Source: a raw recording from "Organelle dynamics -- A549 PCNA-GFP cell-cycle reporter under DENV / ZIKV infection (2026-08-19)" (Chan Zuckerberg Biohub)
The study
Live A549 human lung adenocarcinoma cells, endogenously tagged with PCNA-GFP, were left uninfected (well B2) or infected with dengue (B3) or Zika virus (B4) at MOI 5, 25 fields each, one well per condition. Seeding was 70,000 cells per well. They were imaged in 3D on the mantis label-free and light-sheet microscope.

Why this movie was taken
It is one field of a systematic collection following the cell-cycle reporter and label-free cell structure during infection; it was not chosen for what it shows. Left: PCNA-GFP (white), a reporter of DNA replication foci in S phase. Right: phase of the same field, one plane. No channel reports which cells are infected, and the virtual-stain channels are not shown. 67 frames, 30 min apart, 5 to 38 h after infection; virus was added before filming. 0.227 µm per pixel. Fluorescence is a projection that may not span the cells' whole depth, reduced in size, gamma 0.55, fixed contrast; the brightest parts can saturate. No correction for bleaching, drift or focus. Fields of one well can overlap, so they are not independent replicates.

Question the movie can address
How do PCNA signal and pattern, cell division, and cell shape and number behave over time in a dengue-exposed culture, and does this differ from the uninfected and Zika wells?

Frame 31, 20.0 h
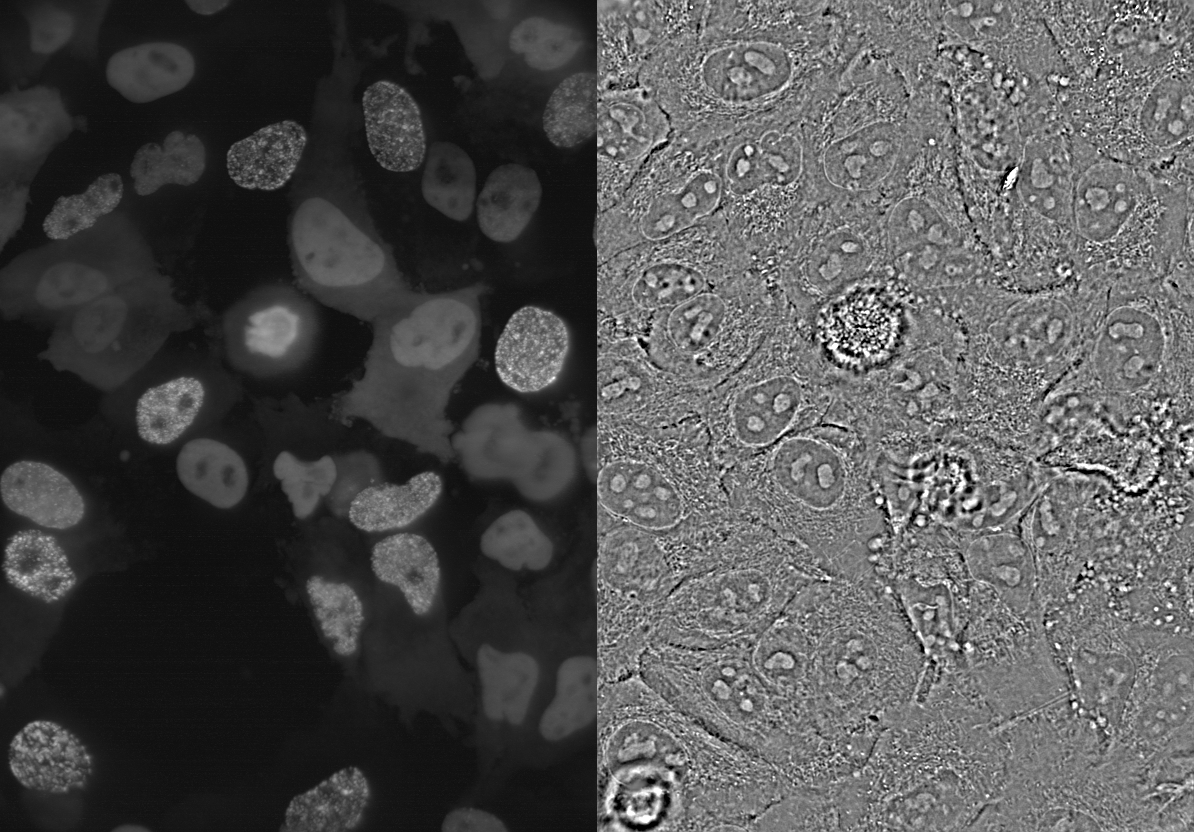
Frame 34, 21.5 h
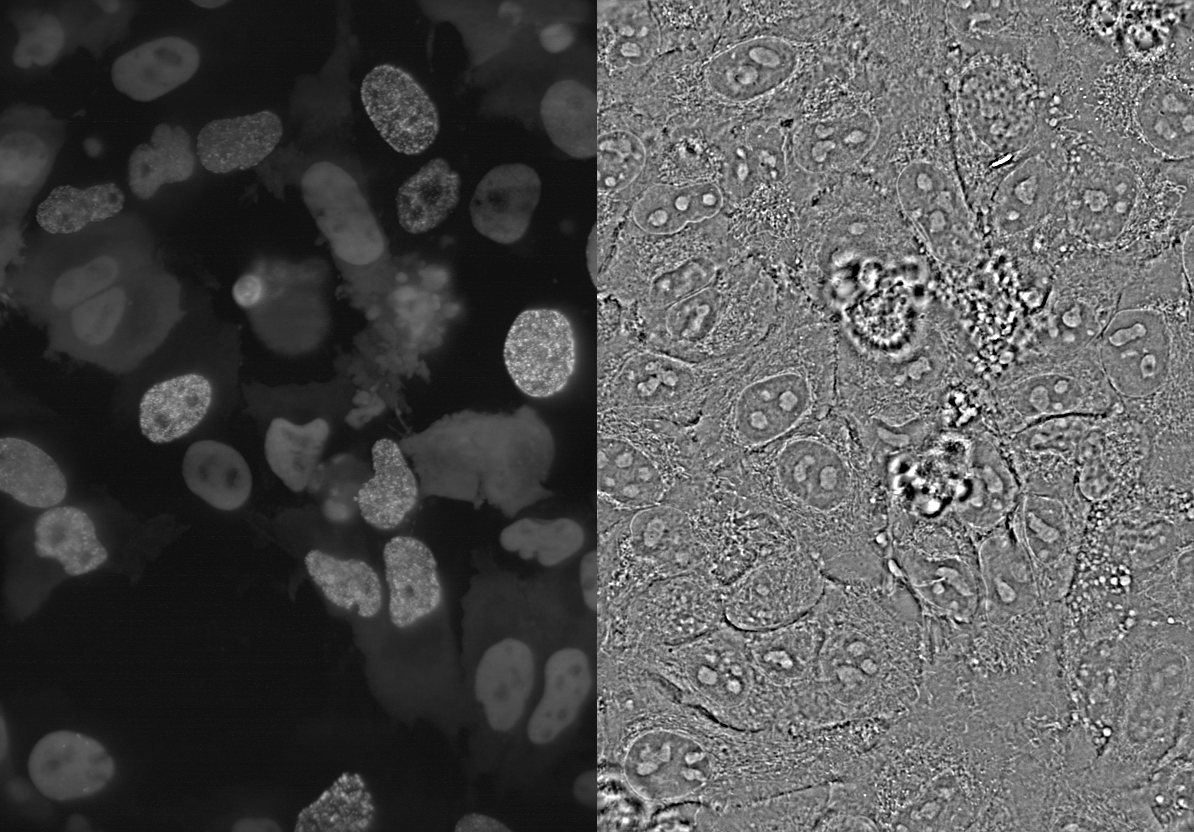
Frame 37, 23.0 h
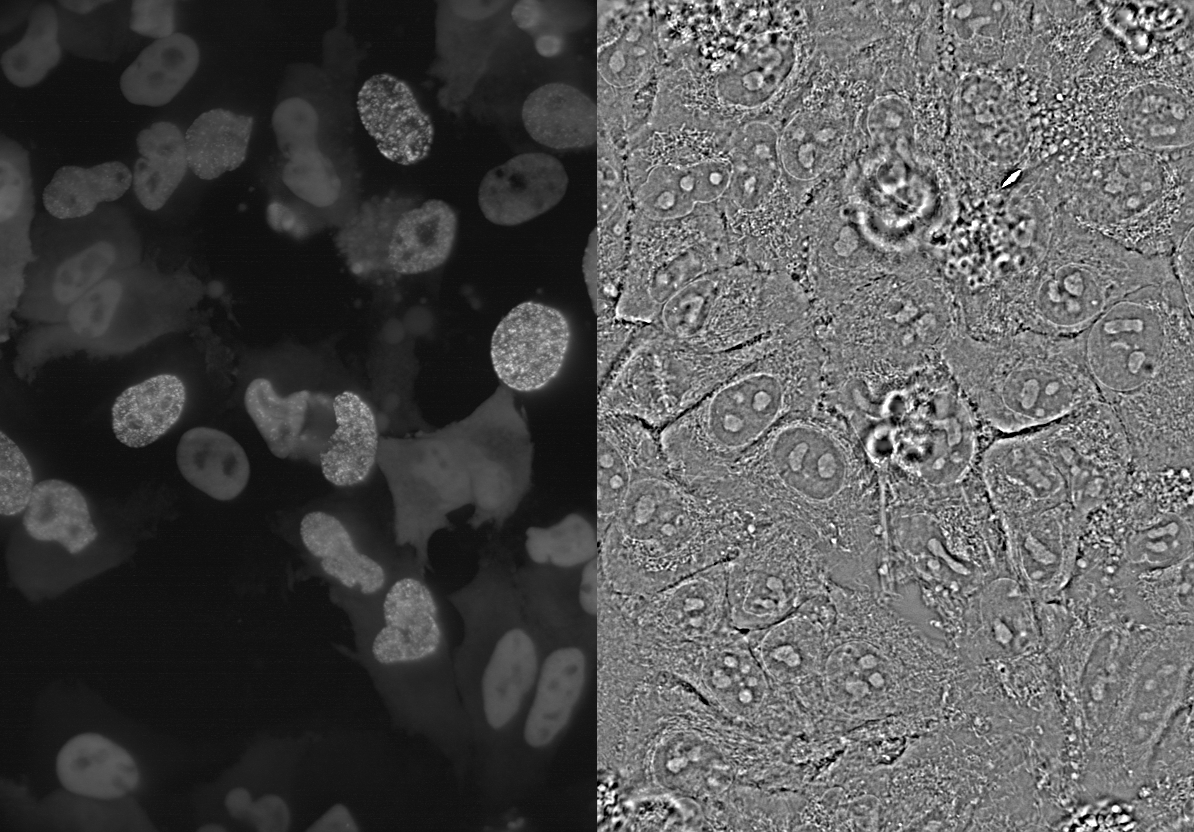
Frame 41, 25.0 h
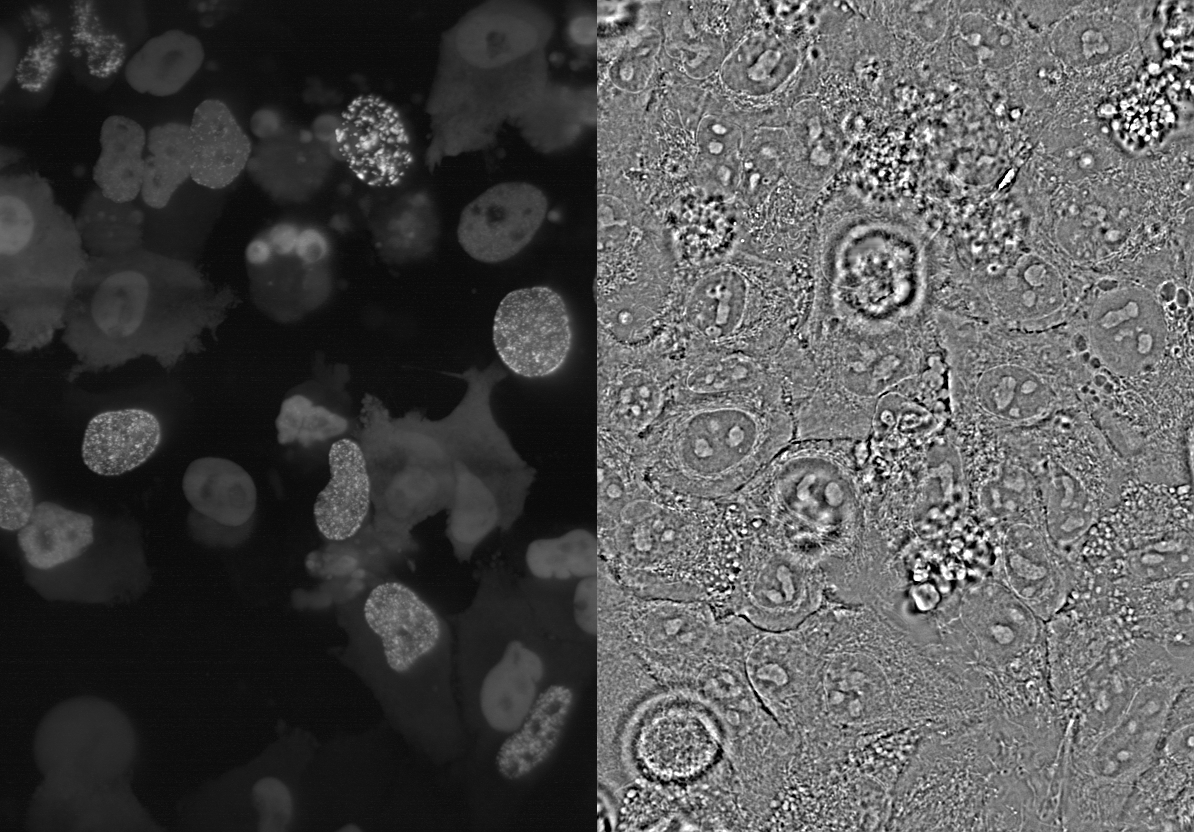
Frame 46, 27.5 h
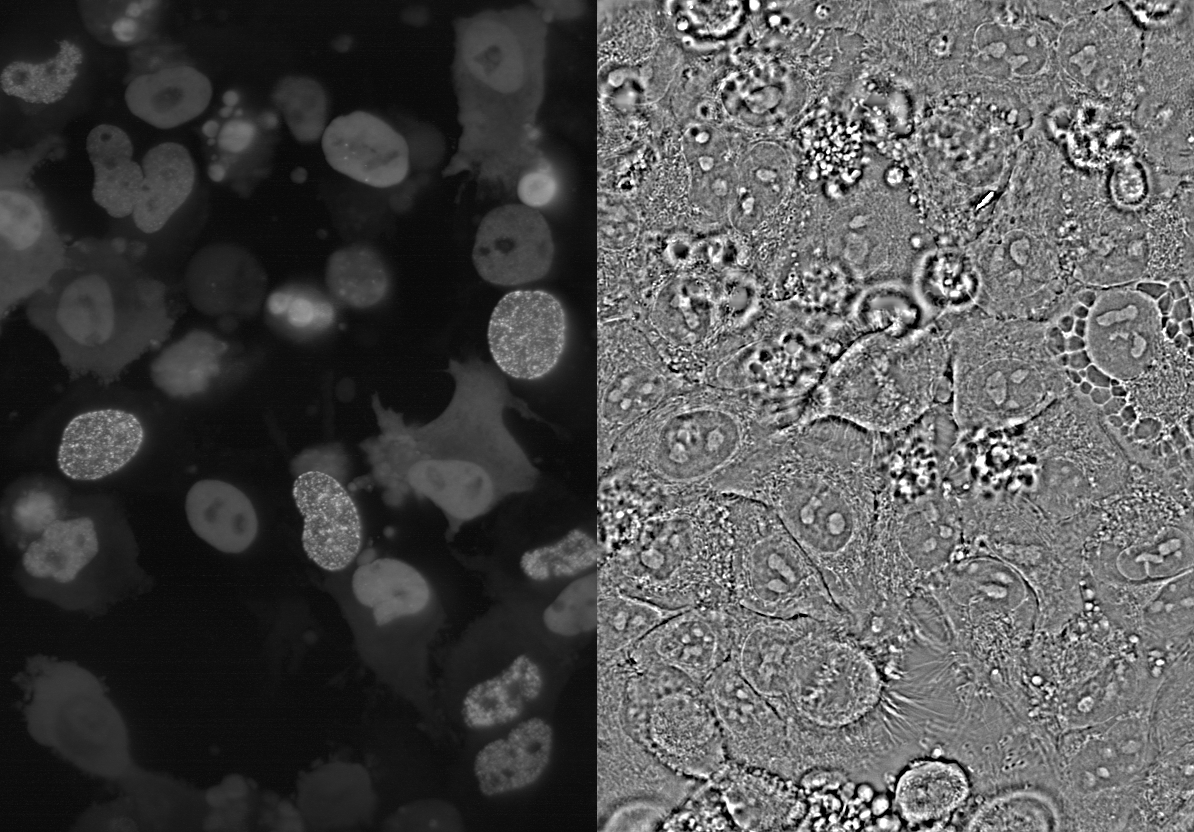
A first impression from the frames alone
Replicating nuclei drop their PCNA foci without a late-S stage, then collapse. Seen: fine foci become even nuclear PCNA within about one or two frames, with no coarse late-S spots, and the cell later shrinks or fragments. In the right-hand nucleus, foci held to 30.0 h, only tiny points mostly at the rim remained by 30.5 to 31 h, and the cell was gone by 32.5 h. Established: S phase normally ends with large late-replicating foci, and clamps come off when forks finish. Inference: replication shuts down before visible collapse, through fork arrest, checkpoint signalling or early death signalling. The delay varies widely: one nucleus that lost foci at about 19 h died only at 29 h.

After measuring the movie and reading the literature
DNA-copying spots vanish early in dengue-exposed cells
In three fields of one dengue-exposed well, about 23 cells that were copying their DNA lost the bright spots marking the copying without the usual final large-spot stage, which never happened in 24 endings in two uninfected fields; most of these cells died soon, some lasted for hours, and two regained spots.

What cannot be said comes first. No channel here shows infection, DNA synthesis, checkpoint activity or caspases, uninfected S-phase deaths were not scored, and each condition is one well. The cause is therefore untested.

A cell copying its DNA gathers PCNA, the clamp that holds the polymerase, into spots that are fine for most of S phase, become large and few at the end, then vanish. The first reader saw nuclei lose fine spots without the large-spot stage and then collapse.

The loss is real. The right-hand nucleus fell from a texture index of 0.105 to 0.030 in one frame at constant size, about 1.5 h before it began to collapse. Across six movies, 118 candidate events were sorted in shuffled order. All 24 endings in two uninfected fields, and all 15 clear endings in three dengue fields before 16 h, passed through large spots. From 16 h the dengue fields gave 26 losses without them, in about 23 cells, against 13 with; uninfected fields gave 0 against 17.

Could the projection have made this? It may not span the whole nucleus, and 30-min frames and gamma display lose detail. But neighbours keep sharp spots in the same frames, and nucleoli become clearer after the loss. Brief dips are less secure: edge sharpness drifted in the main movie. Nuclear PCNA was nearly level in 4 of 7 cells and fell 13-23% in 3.

"Then collapse" is only partly right. Of about 23 dengue cells, 8 collapsed within about one frame, about 12 stayed intact for an hour or more (two for at least 12 and 17.5 h), and 3 are uncertain. Two regained spots. One stayed even for about two hours, re-formed them and reached the large-spot stage while its neighbour kept spots throughout; the other recovered partly. Against this, 17 of 26 losses were followed by death within 6 h, and every Zika loss (3-4, one field) coincided with collapse.

My reading, inferred at about 55%, is that stress stalls replication in individual cells and clamps leave the forks. Death signalling is the main rival and probably explains the near-simultaneous group; a disturbance of this well is not excluded, because some loss times coincide between fields. The nearest paper opened shows hydroxyurea dissolving PCNA foci reversibly (PMC11765805). What is left as new is the same picture without a drug, in a dengue-exposed culture, sometimes reversing. The integrated stress response is a possible trigger, untested here. The record has no paper.

Next: EdU, RPA and phospho-eIF2alpha with an infection marker in replicate wells, a caspase inhibitor, 5-min frames.

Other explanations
1. Early death signalling strips PCNA (about 30% as the main cause). For: 17 of 26 dengue losses end in death within 6 h; 8 of 23 dengue cells and all 3-4 Zika cells collapse within about one frame. Against: 2 cells regained foci and two others stayed intact 12 h or more. It probably explains the near-simultaneous group. Undecided without S-phase deaths in uninfected cells.
2. Coarse stage missed between frames (under 5%). Against: seen in 24 of 24 uninfected and 15 of 15 clear early dengue endings at the same interval.
3. Focus, limited projection depth or display (about 5% for the main effect; higher for one-frame dips). Against: neighbours keep sharp foci and nucleolar shadows become clearer, not blurred, after loss. For: edge sharpness in the main movie drifted from about 0.19 to 0.15 over f33-40, though it rose in D2 at f35-36; small samples.
4. Crowding, medium exhaustion, light damage or a transient disturbance of this well (about 10%). Not excluded: one well per condition, and the uninfected fields hold fewer cells.
5. Abnormal lobed nuclei aborting S. Weak: round nuclei are affected too.

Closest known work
Nearest, opened (passages): PMC11765805. In live HeLa cells hydroxyurea dissolves PCNA foci within about 5 min, PCNA joins the free pool and washout restarts forks. Same: dissolution, release, return. What is left as new: it occurs without a replication drug, in a dengue-exposed culture, in individual cells, from about 18 h, often before death.
PMC7366693 (opened, passages): stress-response activators cut EdU incorporation and fork speed within 1 h, reversibly; virus infection is discussed. No infection experiment or PCNA foci in the passages read.
PMC8265652 (opened, passages): Zika in A549, eIF2alpha phosphorylation rising from 16 to 24 h, late translational shutoff. No DNA replication measured in the passages read; Zika, not dengue.
PMC9093132 (opened, passages): Zika in neural progenitors, DNA damage without Chk1/Chk2 activation, mitotic catastrophe. Different endpoint. It cites Hammack 2019 (J Virol, Zika-induced DNA damage response), not opened.
PMC13462168 (abstract only): DENV-4 causes DNA damage and suppresses DNA-repair genes.
PMC6914801 (abstract only): ATAD5 removes PCNA from stalled forks.
PMC3447815 (abstract only): normal early, mid and late PCNA patterns.

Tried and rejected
Rejected:
- Focus or field-wide artefact as the main cause. The D2 texture fall at frame 35 (median log change -0.61 over 8 nuclei) included at least two ordinary coarse endings.
- Detector blind to coarse stages: it found 64.
- "Loss always leads to collapse".

Results that went against the reading:
- 17 of 26 dengue losses ended in death within the strip; recovery only 2 of 23 cells.
- Zika: all losses at collapse; one field, so no virus difference is claimed.
- Nuclear PCNA fell 13-23% in 3 of 7 cells, so "unchanged" does not hold for all.
- Edge sharpness drifted down in the main movie at f33-40, which overlaps the right nucleus's dip at f35-36 (0.054, 0.069, then 0.128); that dip is not counted as a recovery.
- A one-frame dip in D3 (track 133, f36: 0.061, then 0.143) was not followed up.
- Loss times cluster in two dengue fields (f43-44); not tested statistically.
- Coarse-ending rates: late dengue 0.000-0.014 per S-phase hour, late uninfected 0.050 and 0.101, but 0.010 in one uninfected period, and dengue was already lower early.
- One no-coarse event had a coarse index of 0.24; one ambiguous loss came at 14.5 h.
Not scored: mitosis after loss; S-phase deaths in uninfected fields.

